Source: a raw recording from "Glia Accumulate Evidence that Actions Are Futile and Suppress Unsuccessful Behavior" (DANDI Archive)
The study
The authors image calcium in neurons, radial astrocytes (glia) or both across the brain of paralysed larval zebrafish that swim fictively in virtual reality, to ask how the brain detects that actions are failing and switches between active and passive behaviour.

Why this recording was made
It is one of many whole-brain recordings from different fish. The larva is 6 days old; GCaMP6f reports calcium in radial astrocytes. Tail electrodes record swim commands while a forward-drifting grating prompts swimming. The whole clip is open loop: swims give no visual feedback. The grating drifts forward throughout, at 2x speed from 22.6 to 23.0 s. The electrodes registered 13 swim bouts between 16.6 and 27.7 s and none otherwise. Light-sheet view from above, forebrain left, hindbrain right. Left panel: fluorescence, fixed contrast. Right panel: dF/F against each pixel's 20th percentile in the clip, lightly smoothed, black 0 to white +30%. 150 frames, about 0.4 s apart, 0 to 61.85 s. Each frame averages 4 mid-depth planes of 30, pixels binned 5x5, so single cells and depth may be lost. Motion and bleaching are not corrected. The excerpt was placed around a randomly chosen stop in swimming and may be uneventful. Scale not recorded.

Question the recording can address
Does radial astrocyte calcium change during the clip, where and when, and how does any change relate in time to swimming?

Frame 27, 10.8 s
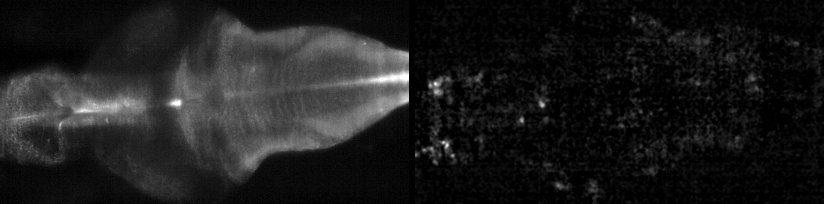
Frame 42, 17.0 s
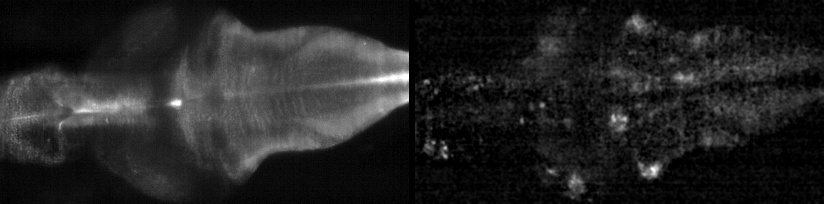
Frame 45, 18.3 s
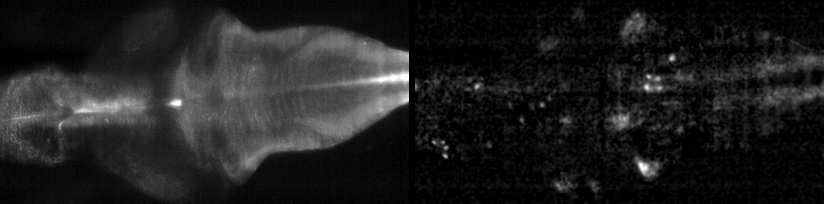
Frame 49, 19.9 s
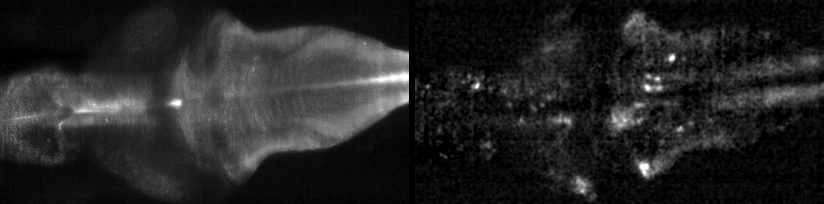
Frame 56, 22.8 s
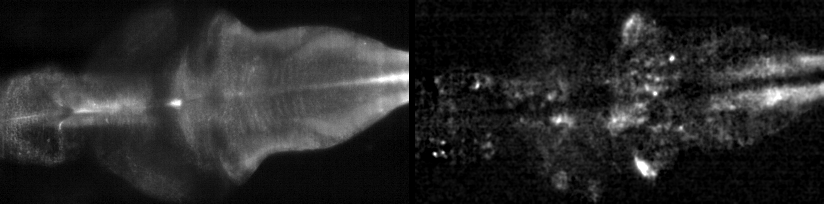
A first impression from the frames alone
Medial and lateral hindbrain trade signal rapidly during swimming while their mean ramps slowly. From 16.6 to 27.7 s the mean hindbrain signal climbs to about 10%, while the medial bands and lateral margins swing in opposite directions within one or two frames (22.8, 24.1, 25.3, 25.7, 27.4 s). The exchange is absent after bouts end. Two processes seem superimposed: a slow, glia-like accumulation and a fast component tied to each attempt. The fast part could be neuropil, glial microdomains with reciprocal control, or depth movement caused by residual muscle effort. If biological, the lateral loss during medial gain is hard to explain by a single noradrenergic drive.

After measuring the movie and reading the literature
Lateral hindbrain zones dip as medial bands brighten
In a paralysed zebrafish larva making futile swim attempts, two matching patches at the sides of the hindbrain tended to dim when bands beside the midline brightened (9 of 10 sharp brightenings); the pattern was significant in five of six fish, one only marginally, but weaker or similar opposition also occurs without swimming, so its cause is unsettled.

The fast opposition is real in these pixels, but the claim that it belongs to swimming failed. Away from bouts, medial and lateral changes still oppose each other in all six fish (r -0.20 to -0.67), more strongly than during swims in three. Alignment to individual attempts could not be run because bout times are not given; at 11 known train onsets the lateral signal rose in five.

What is seen: during 11 s of futile swimming, hindbrain signal climbs to about 13% on average, and the lateral zones peak about a second after the last bout and fade over some 13 s. This is the slow course that the archive describes for radial astrocytes. Meanwhile bands beside the caudal midline brighten in single frames and two lateral zones dim (r = -0.78): in 9 of 10 sharp medial rises lateral fell, and in 6 of 6 falls it rose. The zones match left to right and form one bounded field, not the whole margin.

Repetition: opposition during swims passes a shift test in five of six fish, one marginally (p 0.037); the sixth, neuron-labelled, has 12 swim frames and shows none. Of two neuron-labelled fish, one shows it. Over all six, lateral fell at 57 of 79 medial rises. The field that fluctuates in quiet frames is also the one opposing the medial bands beyond chance in five of six.

Could the preparation of the movie have made it? Averaging four planes can turn axial movement into brightness change, and frames 0.4 s apart alias faster events. Against movement: shifts are at most 0.05 px and the change is a gain of the zone. For it: the upper edge moved 0.26 px between dip and peak frames, fine structure fell with medial peaks, and focus and shift proxies explain 37% of lateral variance here, though r stays -0.70 without them. Movement is not excluded. The baseline is a fixed per-pixel level and cannot create frame-wise opposition.

Cause is untested. I favour, at 0.35, fast neural or neuropil activity in which motor regions and a dorsolateral sensory field oppose each other. The nearest paper opened, PMC6947483, shows motor-locked suppression of lateral-line input, including afferent output in the MON. The zone's identity, its synchrony despite ipsilateral input, and persistence in quiet speak against a simple reading. What remains new is a bilateral field in a glial channel opposing medial bands. The Cell paper was not available. Decisive: single planes, bout times, a reference dye and lateral-line ablation.

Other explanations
1. Axial movement or deformation, including movement with motor effort, 0.25. For: four averaged planes and no reference dye; focus/shift proxies explain 7-37% of lateral swim variance in five fish and 77% in 15986368, and 6-54% in quiet; upper edge shift 0.26 px; quiet swings persist. Against: in the five other fish opposition remains after removing proxies (-0.70, -0.42, -0.75, -0.47, -0.33; the proxies also respond to real signal); gain-like change; sharp field in differently labelled fish. 
2. Ongoing spontaneous or vibration-driven activity in a bounded sensory field, linked to medial bands at all times and not specifically to swimming, 0.25. For: quiet opposition in 6/6; large quiet swings, some near the Nyquist rate (1.36 Hz in 15986373), so aliased. Against: shift nulls p <= 0.037 in five fish, which show linkage but not swim specificity. 
3. Fast reciprocal control within radial astrocytes, 0.12. For: main label is glial and the zone also carries a slow rise. Against: seen in one neuron-labelled fish; single-frame recovery is fast for glia (inference); cell-like spots in the channel.

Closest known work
Nearest: PMC6947483 (opened): fictive swimming suppresses spontaneous hair-cell glutamate release within 50 ms, recovering within 100 ms, and afferent output in the MON (text citing its Fig. S3). Same: fast motor-locked suppression in immobile larvae, hindbrain sensory target. Differs: neuronal glutamate sensor, single synapses. Left as new: a bilateral field in a glial channel opposing medial bands at frame resolution, also outside swimming; identity with the MON is not shown. 
PMC8530527 (opened): corollary discharge about halves afferent spiking in bouts; peripheral. 
PMC1693910 (opened): lateral-line afferents form a compact lateral hindbrain neuropil, ipsilateral. 
PMC11839093 (opened): neuromast stimulation activates ipsilateral MON. 
PMC12265949 (opened): norepinephrine, astroglia and L-MO, excitation then delayed inhibition. 
PMC12889612 (opened): slow astrocyte activation in futility. 
PMC6134141 (opened): hindbrain imaging in swimming; suppressed pixels mostly cerebellar and stimulus-related.

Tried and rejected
Rejected: rigid in-plane drift as sole cause; display clipping, lateral ROIs <1% in dF/F panel and analysis on linearised fluorescence with saturated pixels removed; shot noise, left-right r 0.96; one-fish oddity. Not supported: consistent dip at train onset; opposition restricted to swimming. Not possible: alignment to individual bouts, single planes, reference dye.

